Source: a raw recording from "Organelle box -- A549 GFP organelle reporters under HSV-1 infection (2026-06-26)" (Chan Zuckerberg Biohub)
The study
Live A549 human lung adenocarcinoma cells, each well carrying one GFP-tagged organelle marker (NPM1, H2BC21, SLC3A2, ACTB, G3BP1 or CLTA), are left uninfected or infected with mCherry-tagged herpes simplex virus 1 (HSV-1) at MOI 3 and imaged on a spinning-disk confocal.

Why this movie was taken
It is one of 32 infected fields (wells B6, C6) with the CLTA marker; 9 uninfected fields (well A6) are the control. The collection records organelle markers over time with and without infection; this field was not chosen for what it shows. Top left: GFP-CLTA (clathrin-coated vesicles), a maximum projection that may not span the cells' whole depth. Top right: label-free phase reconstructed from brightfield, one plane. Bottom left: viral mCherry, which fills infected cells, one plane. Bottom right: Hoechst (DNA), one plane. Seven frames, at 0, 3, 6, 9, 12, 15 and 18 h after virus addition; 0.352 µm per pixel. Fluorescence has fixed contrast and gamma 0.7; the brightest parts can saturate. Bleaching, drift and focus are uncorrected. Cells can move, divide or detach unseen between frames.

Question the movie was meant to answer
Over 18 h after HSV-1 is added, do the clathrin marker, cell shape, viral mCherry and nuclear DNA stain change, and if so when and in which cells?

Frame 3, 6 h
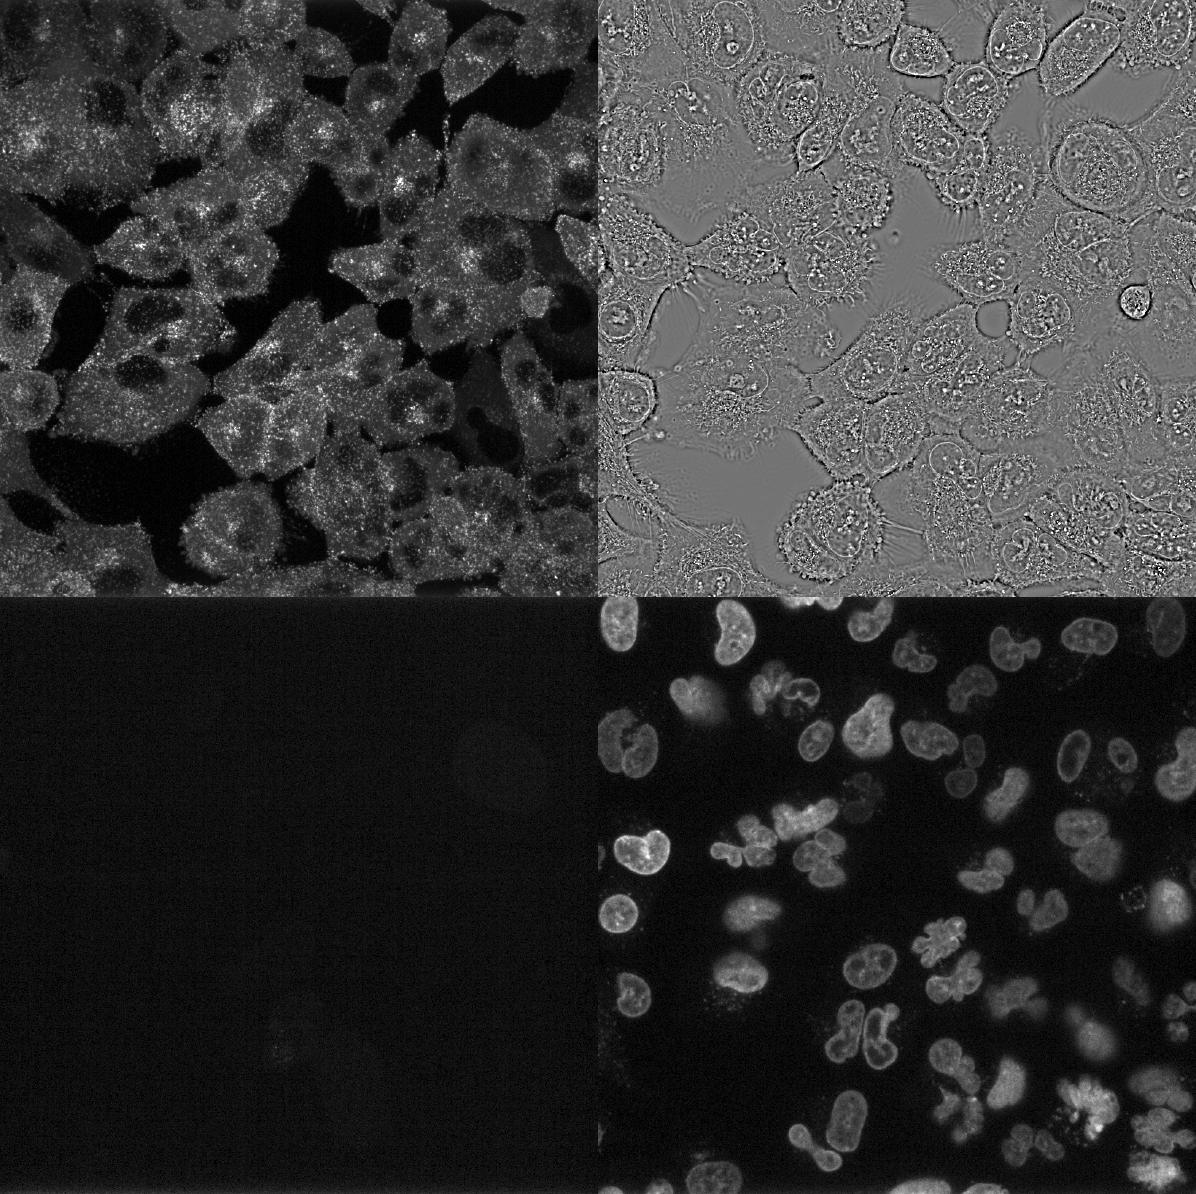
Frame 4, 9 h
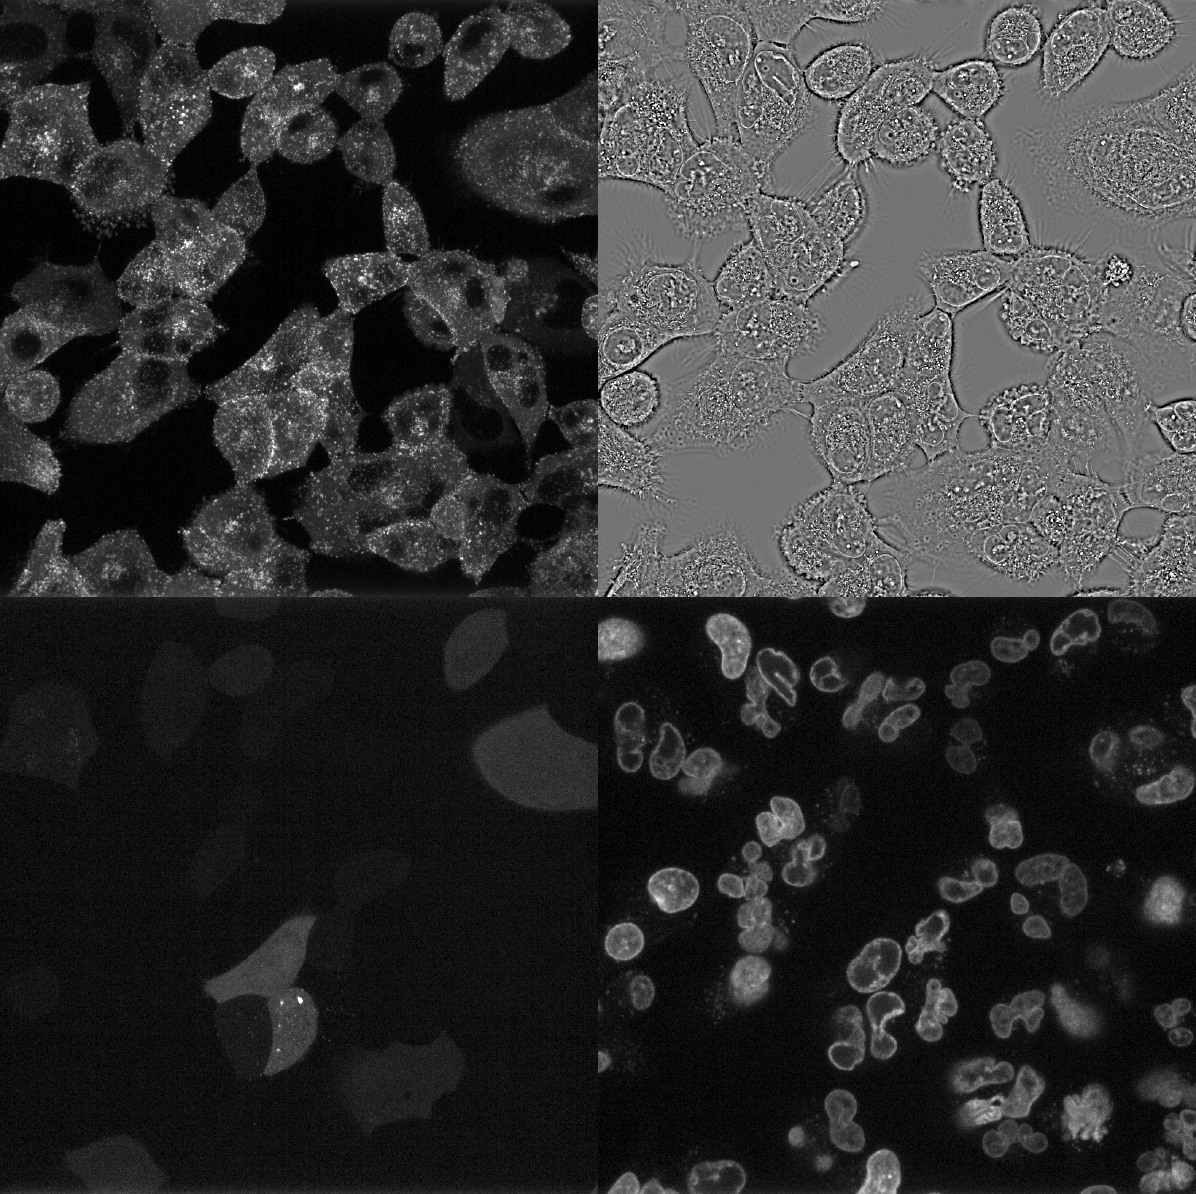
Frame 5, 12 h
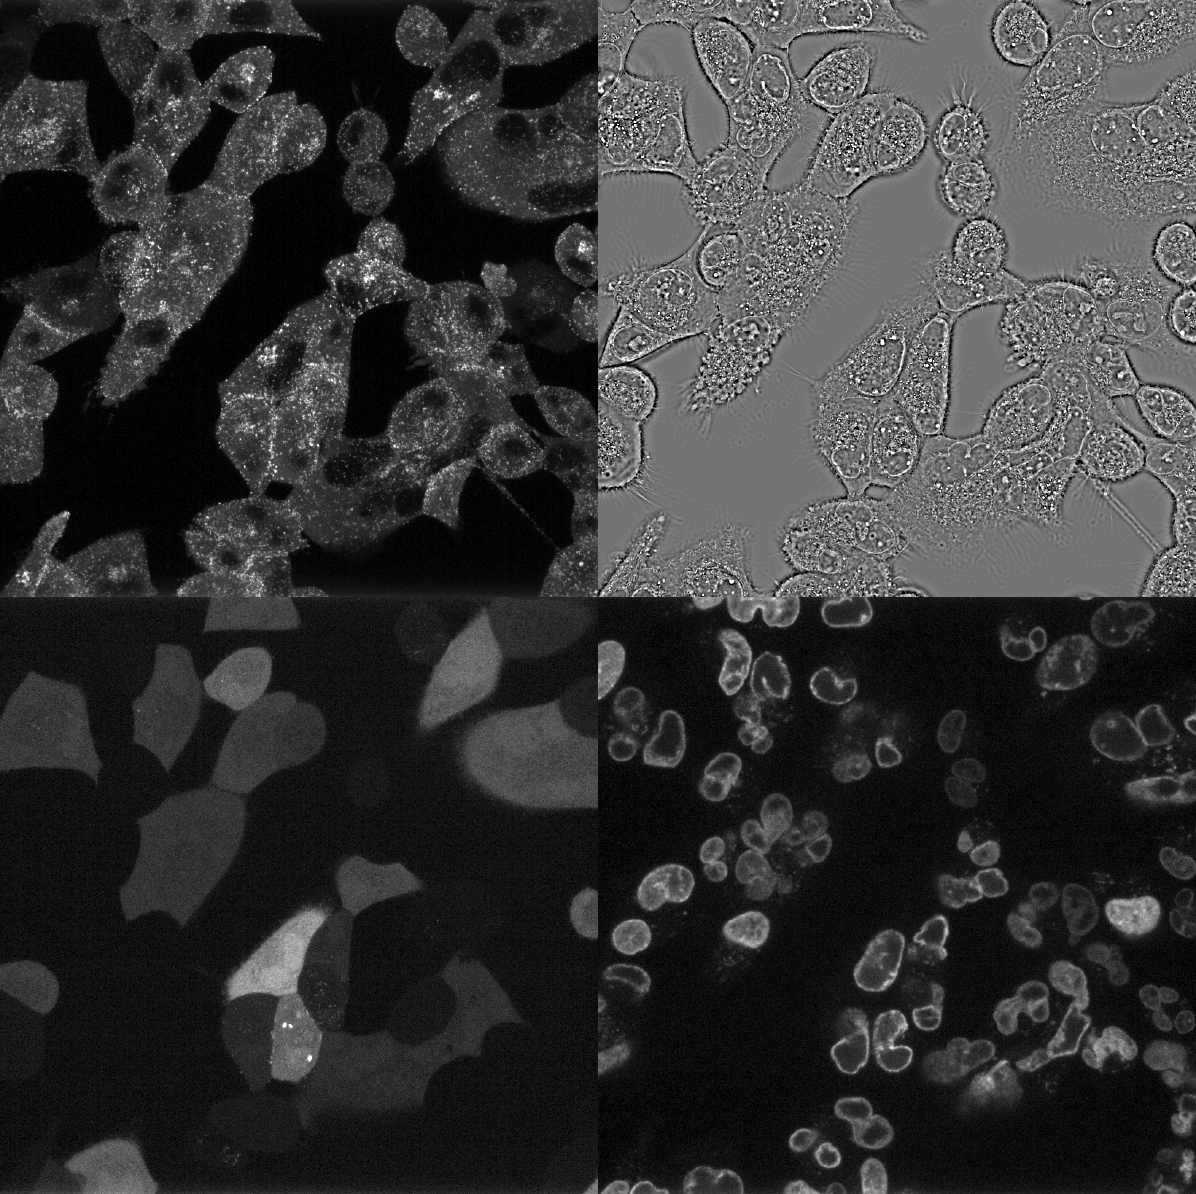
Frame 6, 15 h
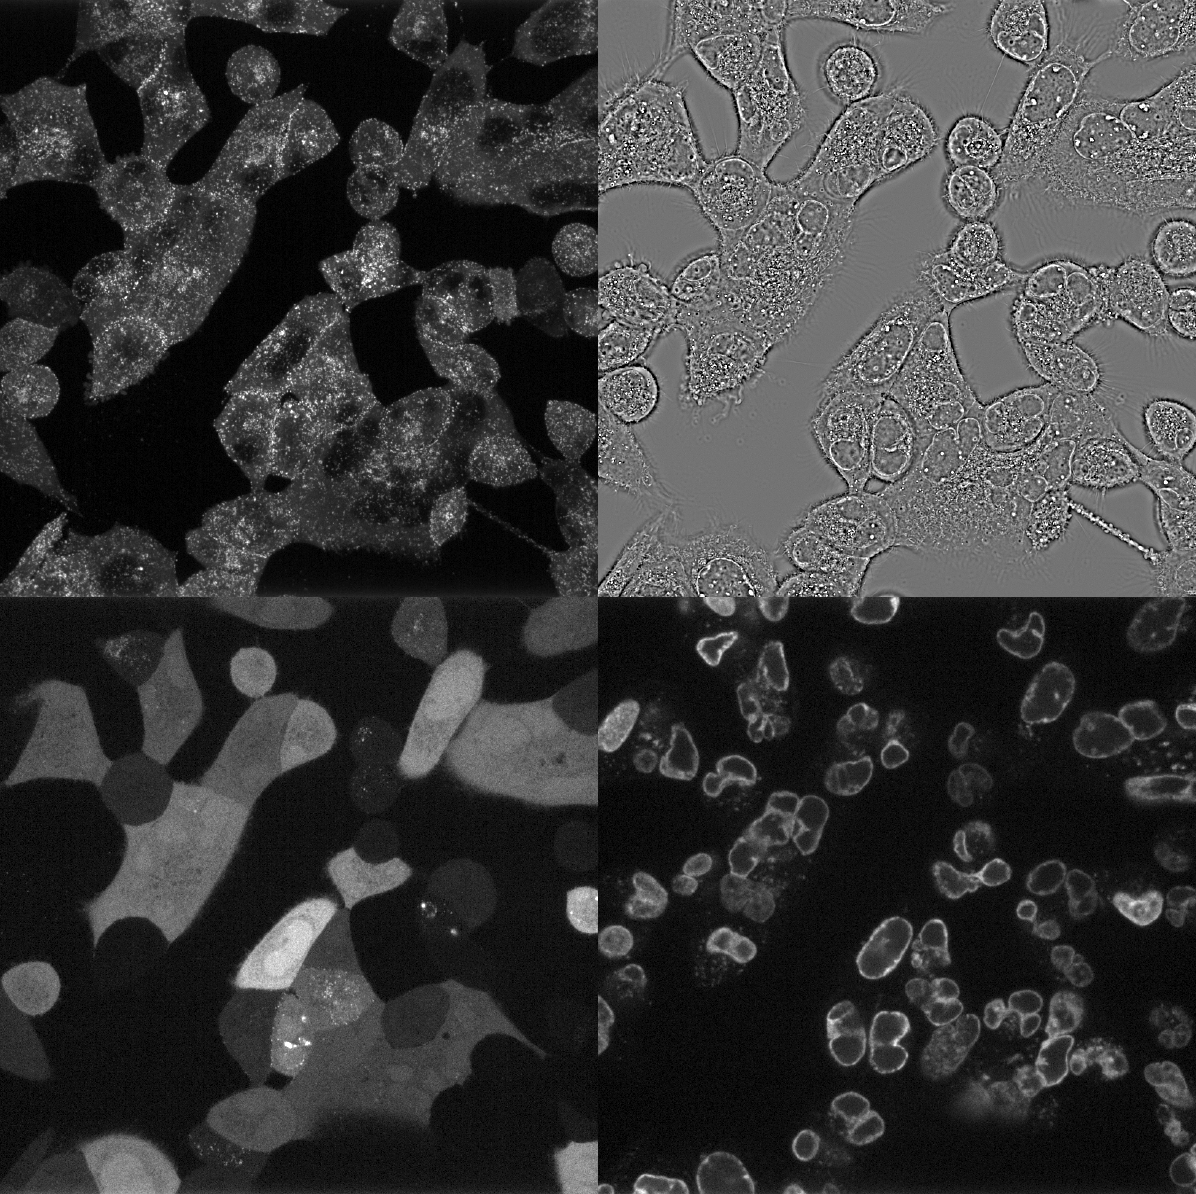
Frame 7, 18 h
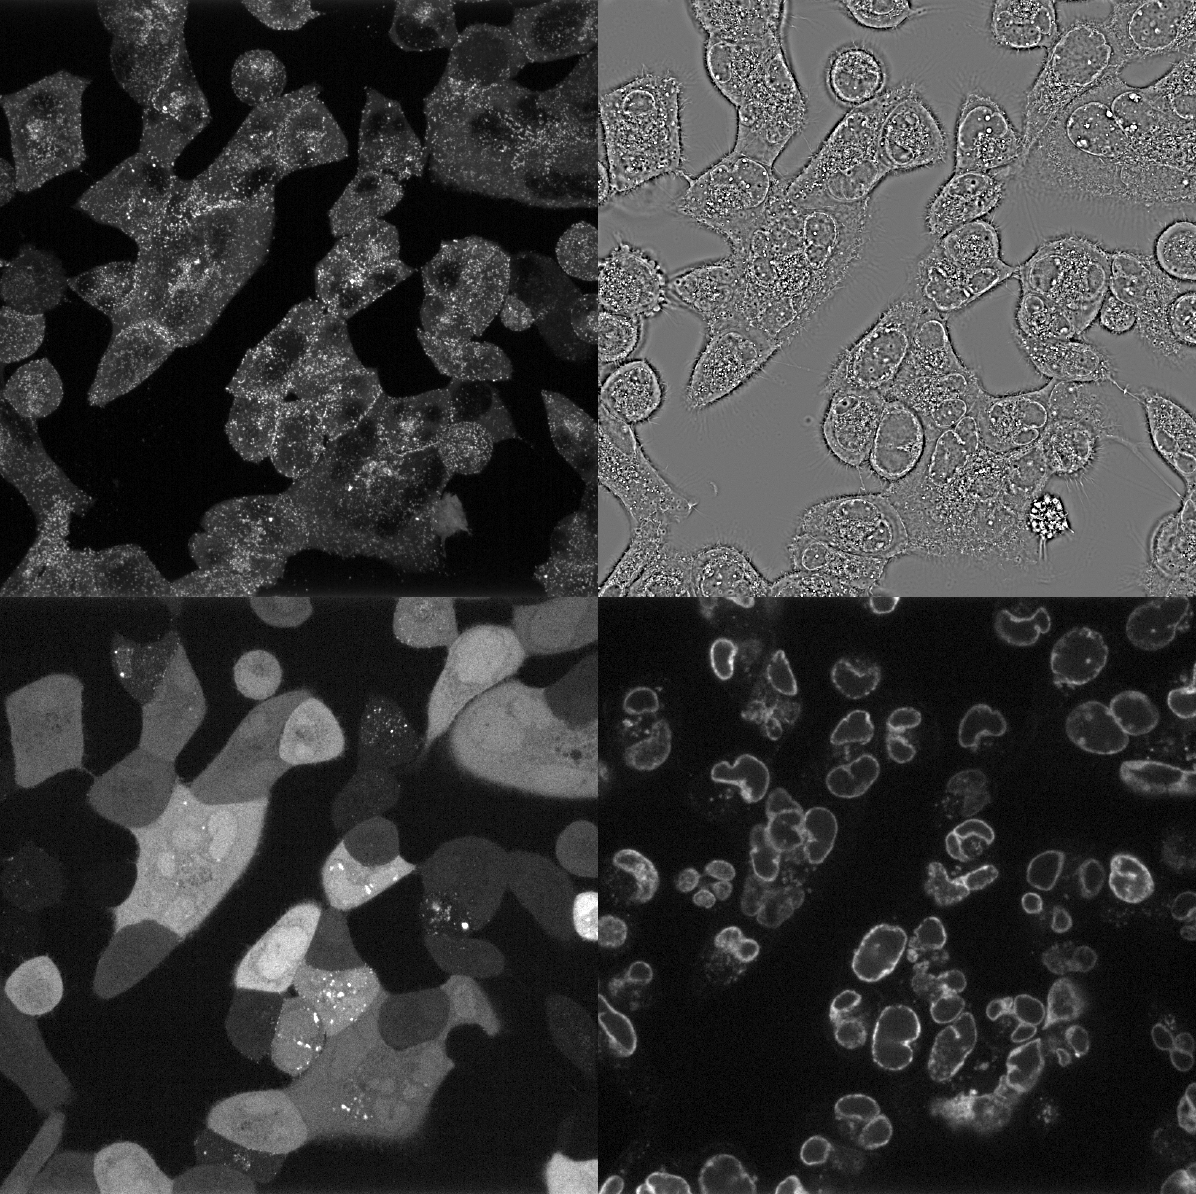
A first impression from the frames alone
Nuclear hollowing is uncoupled from viral reporter level. Seen: the dim central cell has a hollow, Hoechst-rimmed nucleus at 9 h but is still dim at 18 h. The round cell left of centre is rimmed at 12 h with mCherry barely above background, then positive at 15 h. Rims mark about three-quarters of measurable nuclei at 18 h, including in dim cells. Known: growing HSV-1 replication compartments push host chromatin outward. Inference: some cells may rearrange chromatin, and perhaps replicate viral DNA, while making little reporter. They could be late, restricted at the reporter's expression stage, or carrying reporter-defective genomes; host chromatin could also respond without replication.

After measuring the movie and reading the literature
Nuclei hollow out while viral reporter stays dim
In herpes-infected cells the DNA stain is cleared to the edge of the nucleus as often in cells with weak viral red reporter as in bright ones by 18 h, although earlier the two rise together; one cell of 172 nuclei counted stayed reporter-negative with a hollow nucleus to 18 h.

No movie here shows viral DNA, ICP8 or a replication block, so the cause of the hollowing is untested. HSV-1 replication compartments are known to push host chromatin to the nuclear rim; the reader saw such rims in cells with little viral mCherry.

That observation holds. At 18 h in three infected fields, 16 of 23 dim nuclei (mCherry below 25) and 51 of 78 brighter ones are rimmed, against 4 of 244 control nuclei at 9-18 h. The central dim cell's rim ratio rises from 1.2 to 3.5 between 6 and 9 h at mCherry 10; mCherry then levels off at 22 while neighbours reach 86 and 179. Its sampled ratio later drops to 1.5, in a lobed nucleus. The round cell is modestly rimmed at 12 h with control-level mCherry, then 19 at 15 h and 48 at 18 h.

Single Hoechst planes and focus could make part of this. Infected fields are sharper than controls. In a matched sharpness band the difference remains (87/168 against 3/19), though rims raise sharpness too.

'Uncoupled' is too broad. Rim and mCherry are correlated at 9 h (rho 0.60) and 12 h (0.53) and unrelated at 18 h (0.02). Saturating rims with a reporter still accumulating would give this. Rim at 6 h predicts mCherry at 9 h (partial rho 0.39, CI 0.17-0.59), but not from 9 or 12 h, and the sign is negative from 15 h. In B6_12 the rimmed share falls from 49 to 36%, against simple saturation. So a general lead of rim over reporter is not shown. By 18 h, 0 of 43 main-field nuclei were at control level: its dim cells are weak, not negative.

One cell in C6_4, of 172 nuclei in four infected fields, is the exception. It is unrimmed at 3-6 h and hollowing at 9-18 h, with mCherry in nucleus and cytoplasm equal to empty background at 15-18 h, while CLTA is retained. My first CLTA reading hit its neighbour and was redone. Very late onset, a silent or defective reporter, leakage, and chromatin change without replication are not separated.

The nearest paper opened, PMC6832731, shows margination concurrent with compartment growth in live infection. PMC5161387 shows mCherry level tracking genomes replicating. PMC12153267 shows abundant viral DNA below maximal late expression. I found no cell-by-cell comparison of rim with diffuse reporter, within open abstracts only.

Conclusion: real and reproducible, mostly a known process seen against a variable reporter; a single reporter-negative cell merits viral DNA staining.

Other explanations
1) Reporter-defective, silenced or restricted viral genomes. About 10% for dim rimmed cells generally; about 40% for the one C6_4 cell. That cell is unrimmed at 3-6 h and partly or fully hollow at 9-18 h, with nuclear mCherry 4.9, 4.5, 5.5, 5.0. In its cytoplasm it is 5.65 and 5.40 at 15 and 18 h, equal to the empty area beside it (5.36, 5.36), while the touching cell reads 8.2 at 18 h. Not excluded: very late reporter onset, or a neighbour's touching lobe confusing the outline. 
2) Leakage of mCherry from a dying cell. My first CLTA reading sampled the neighbouring cell and is withdrawn. Remeasured, its own cytoplasm has CLTA 55-58 against 1 in empty area at 15-18 h, so membrane-bound CLTA is kept. The cell is rounded with a protruding nucleus, so leakage of soluble mCherry is less likely but not excluded. 
3) Focus. Infected fields are sharper than controls, which inflates the contrast. At matched sharpness (0.30-0.40): infected 87/168 rimmed, controls 3/19; at 0.25-0.30: 16/80 and 0/19; at 0.15-0.25 almost none in either. So it is not the main cause, but rims themselves raise this sharpness measure, so matching is imperfect, and rim scores miss blurred nuclei. 
4) Nucleoli: do not fit full hollows, where clearing fills nearly a whole lobe; may explain weak rims. 
5) Chromatin response without viral DNA replication: untested here. In EBV, blocking viral DNA synthesis leaves compaction but blocks margination (PMC9973336); HSV-1 may differ. 
6) Stray light from bright neighbours raises apparent mCherry in dim cells, so it cannot create negative ones.

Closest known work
Nearest: PMC6832731 (opened by passages). Live Hoechst plus EYFP-ICP4 HSV-1 in Vero cells, MOI 5: enlarged compartments and margination are concurrent. Same: chromatin driven to the rim in live HSV-1 infection. Differs: the reporter sits in the compartment; no comparison of rim with a diffuse reporter's level. Left as new: only the per-cell comparison and one reporter-negative hollow cell.
PMC5161387 (opened): mCherry level tracks viral gene expression and number of genomes replicating; cells keep their rank. Differs: no chromatin in passages read.
PMC12153267 (opened): sorted Venus-Us11 populations; genome copies rise 57.8-fold f1 to f3, no significant change f3 to f4. Same: abundant viral DNA below maximal reporter. Differs: late reporter; no chromatin imaging in passages read.
PMC9973336 (opened): EBV margination needs viral DNA synthesis, not true late genes. Differs: EBV.
PMC2374905 (opened): ICP8 compartments fill the nucleus and exclude histone H1.
PMC6570482, PMC7948757, PMC10901367, PMC10374626 (opened): heterogeneous single-cell HSV-1 infection.
PMC5378911, PMC5473834: abstracts only, margination.

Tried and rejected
Rim independent of reporter at all times: rejected for 6-12 h (rho 0.37-0.60). 
Rims generally precede reporter: rejected beyond 6 h (partial rho 0.07, -0.06, -0.26 from 9, 12, 15 h; a check: 4/7 against 14/28). C6_0 alone showed no rim-reporter correlation at 6 h (rho -0.01, n=45) or 15 h (0.10), but 0.47, 0.55 and 0.41 at 9, 12 and 18 h. 
B6_12 rims peak at 49% at 12 h and fall to 36% at 18 h, against simple saturation; small n (25) and segmentation may contribute. 
Automatic reporter-negative rimmed calls: of six in infected fields at 12-18 h, one is a textured, merely outlined nucleus and two are the same C6_4 cell; the same pass flagged three control nuclei. 
CLTA reading of the C6_4 cell in a check was off target and was replaced. 
Focus as sole cause and nucleoli as cause of full hollows: not supported.

